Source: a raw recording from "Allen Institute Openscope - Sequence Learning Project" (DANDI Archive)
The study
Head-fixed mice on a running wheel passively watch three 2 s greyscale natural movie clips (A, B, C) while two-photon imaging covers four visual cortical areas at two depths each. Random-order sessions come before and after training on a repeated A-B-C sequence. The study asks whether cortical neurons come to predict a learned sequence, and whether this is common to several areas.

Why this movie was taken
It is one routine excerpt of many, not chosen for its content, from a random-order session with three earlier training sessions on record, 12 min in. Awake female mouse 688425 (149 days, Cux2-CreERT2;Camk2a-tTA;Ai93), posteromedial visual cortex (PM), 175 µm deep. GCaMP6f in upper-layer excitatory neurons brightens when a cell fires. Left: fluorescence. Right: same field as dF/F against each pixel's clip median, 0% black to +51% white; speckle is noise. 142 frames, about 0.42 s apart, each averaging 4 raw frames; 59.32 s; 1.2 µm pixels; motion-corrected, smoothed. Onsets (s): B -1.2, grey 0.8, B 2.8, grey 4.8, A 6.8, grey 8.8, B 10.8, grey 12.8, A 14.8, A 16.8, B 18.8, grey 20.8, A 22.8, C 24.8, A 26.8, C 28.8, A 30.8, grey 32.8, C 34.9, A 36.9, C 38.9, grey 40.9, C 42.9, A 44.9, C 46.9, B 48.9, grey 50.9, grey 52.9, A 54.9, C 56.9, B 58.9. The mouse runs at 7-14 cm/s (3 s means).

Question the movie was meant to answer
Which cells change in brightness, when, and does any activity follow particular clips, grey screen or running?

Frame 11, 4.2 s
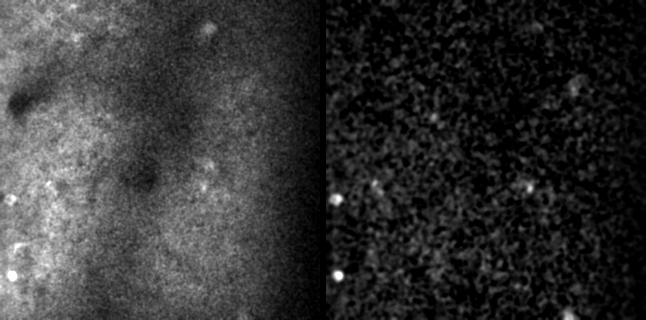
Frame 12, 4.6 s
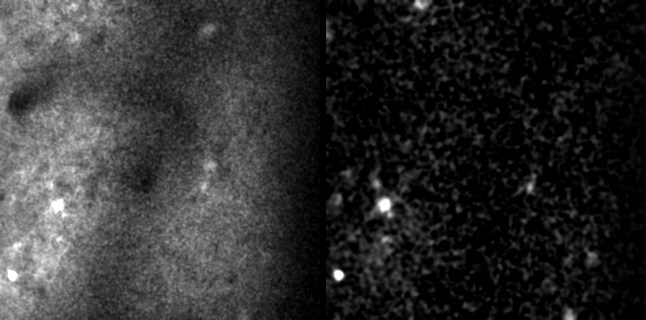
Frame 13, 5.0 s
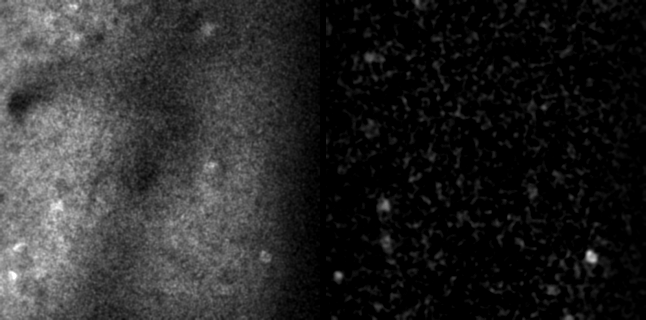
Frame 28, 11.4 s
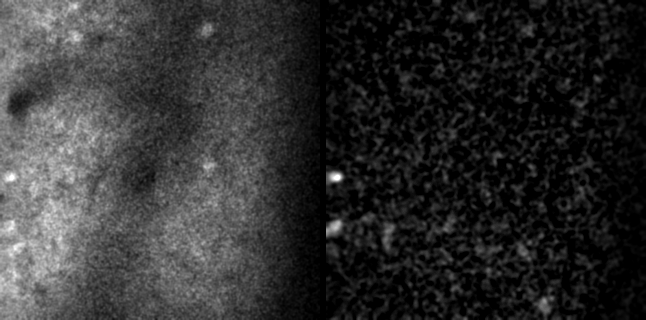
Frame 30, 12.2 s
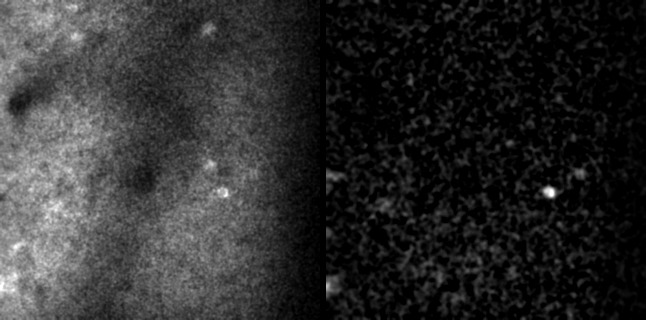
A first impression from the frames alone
A local diffuse patch brightens in grey without a distinct soma. Frames: a mottled patch larger than a soma appears at about the same place at 1.7, 10.1, 13.5, 33.7 and 42.1 s, all 0.7 to 1.3 s into a grey period. It follows B, A, B, A and C. It is not evident in most sampled clip frames, nor clearly at 21.9 or 52.2 s in other greys. The notes do not describe it as a recurring feature. Inference: it could be grey-linked neuropil (axons or dendrites), an out-of-focus active cell, or slow axial or vascular movement. Leak of screen light should be spread over the field and would not be confined here.

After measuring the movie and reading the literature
A branched, cell-like structure brightens during grey screen
A faint patch at the edge of this mouse-brain movie is a set of branching nerve-cell processes, probably one neuron's dendrites with the cell body out of view, that brightened in most grey-screen periods and in none of the 20 movie clips of this one minute.

What cannot be tested comes first. The cell body is out of view, so that this is one neuron, that these are dendrites, and that they report its firing are inferences. The evidence is one structure in one minute with nine greys.

What is seen: the patch near the bottom edge is a fan of thin branches, about 50 by 86 µm. It brightens in 7 of 9 greys and 0 of 20 clips. With its shape taken from a single grey, it is recovered in 6 of the other 8 greys and no clip; assigning one borderline event differently gives 5 of 8. A whole-field corrected scan selects it, and mirrored, flipped and displaced shapes do worse. Branches defined in one half of the movie rise together in the other half (r 0.69-0.84), unlike neuropil elsewhere. One cell filling with calcium would do this.

What goes against a simple story: one grey (20.8 s) is silent; peaks vary from 0.9 to 1.8 s, and in the 4 s grey come at about 2.1 and 3.8 s. A circular-shift test gives only p=0.02. Field-wide components explain 40% of the signal, more than chance, so it partly shares activity with its surroundings; grey selectivity remains after removal (p 4e-4). A separate fibre follows it loosely. The same field three days earlier shows no such arbour.

Could processing have made it? The dF/F panel only rescales, and all measurements used the fluorescence panel. Four-frame averaging and smoothing can blur branches and hide event starts, but cannot create the same tree in repeated greys. Cropping removes whatever lies below the edge. Contrast is fixed, and no patch pixel is clipped to black. The choice of excerpt could exaggerate the perfect clip silence. Motion is below 0.15 px, and a focus proxy is unrelated (r -0.01).

Other movies: the same mouse's other two fields contain grey-selective somata. One anteromedial soma with radiating processes shows what a complete arbour looks like, but its grey selectivity is imperfect (4 of 6 greys, one rise starting early). 

The first reader's grey-linked dendrites are favoured over its diffuse neuropil, movement or leaked light. 

Nearest opened paper: PMC10192216 reports mean transients at offset to grey in the same mouse line, with dendrites imaged. PMC10849505 describes grey-period cells in a sequence design, and PMC6974354 co-active branches. What remains new is one example in PM with natural movies. I found no source paper. Whether training shaped it is untested; the full session could say.

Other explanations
1. Processes of several grey-active cells, or an axon bundle: about 16%. For: branch r below 1; a separate fibre at x about 130 correlates 0.40-0.64 with the main branches. Against: a coherent fan peaking together.
2. Diffuse neuropil: about 3%. For: field components share 40% of variance. Against: resolved branches, flat ring, residual still grey-selective.
3. Axial, lateral or vascular movement: below 1%. For: axial position not recorded. Against: motion, frame similarity and focus proxy.
4. Leaked screen light: below 1%. It would not trace branches or spare two greys.
Sub-hypotheses, not exclusive of the above: the parent is the soma at (209,286) in 15326, about 10%. For: within about 5 px of the brightest arbour node and grey-selective (p 4e-4; 5 of 10 greys above 5 MAD, one of 19 clips at 5.0). Against: branches point to the bottom edge; the planes match well (r 0.82). Local dendritic events without somatic firing, about 3%, untestable without the soma.

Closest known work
NEAREST: PMC10192216 (opened). Same mouse line and indicator, L2/3 somata at 175 µm and apical dendrites at 50-75 µm; text and Fig. 9 caption report mean dF/F transients at stimulus offset to grey (figure not viewed). Differs: V1, Gabors and visual flow, averages over ROIs. Left as new: one example arbour in PM at 175 µm, active in grey and in none of 20 natural-movie clips.
PMC10849505 (opened): L2/3 V1 sequence learning; a subpopulation active about 300 ms after grey onset and another ramping before its end, also before training. Differs: V1 gratings, no dendrites.
PMC6974354 (opened): L5 V1 tuft branches co-active (r at least 0.92), branch-specific events rare. Differs: L5, not grey-locked, higher r than here.
PMC6879601 (abstract only): L2/3 tuft removal does not alter orientation tuning. No grey result.

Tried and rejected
Raw patch mean: contaminated by field-wide rises in B at 4.2 and 11.4 s. 
Template from all grey events: circular, replaced by a one-event template. 
Branch masks chosen and tested on the same frames, with a 3-frame peak window: circular, replaced by the split-half test with a 7-frame window. 
The template in 15326: small grey bias (p 0.003-0.009), two frames at z 4.0 coinciding with the soma at (209,286), not counted as a repeat. A template-sized event would give z 10.6 if the plane were identical. 
Preceding-clip dependence: both silent slots follow B, but three other greys after B respond; no conclusion. 
Matching to the soma at (105,182): r 0.45, within grey 0.28, not the same cell. 
One soma ROI returned nan and one branch mask was empty; ignored. The first version of the neuropil control failed on a coding error and was rerun.

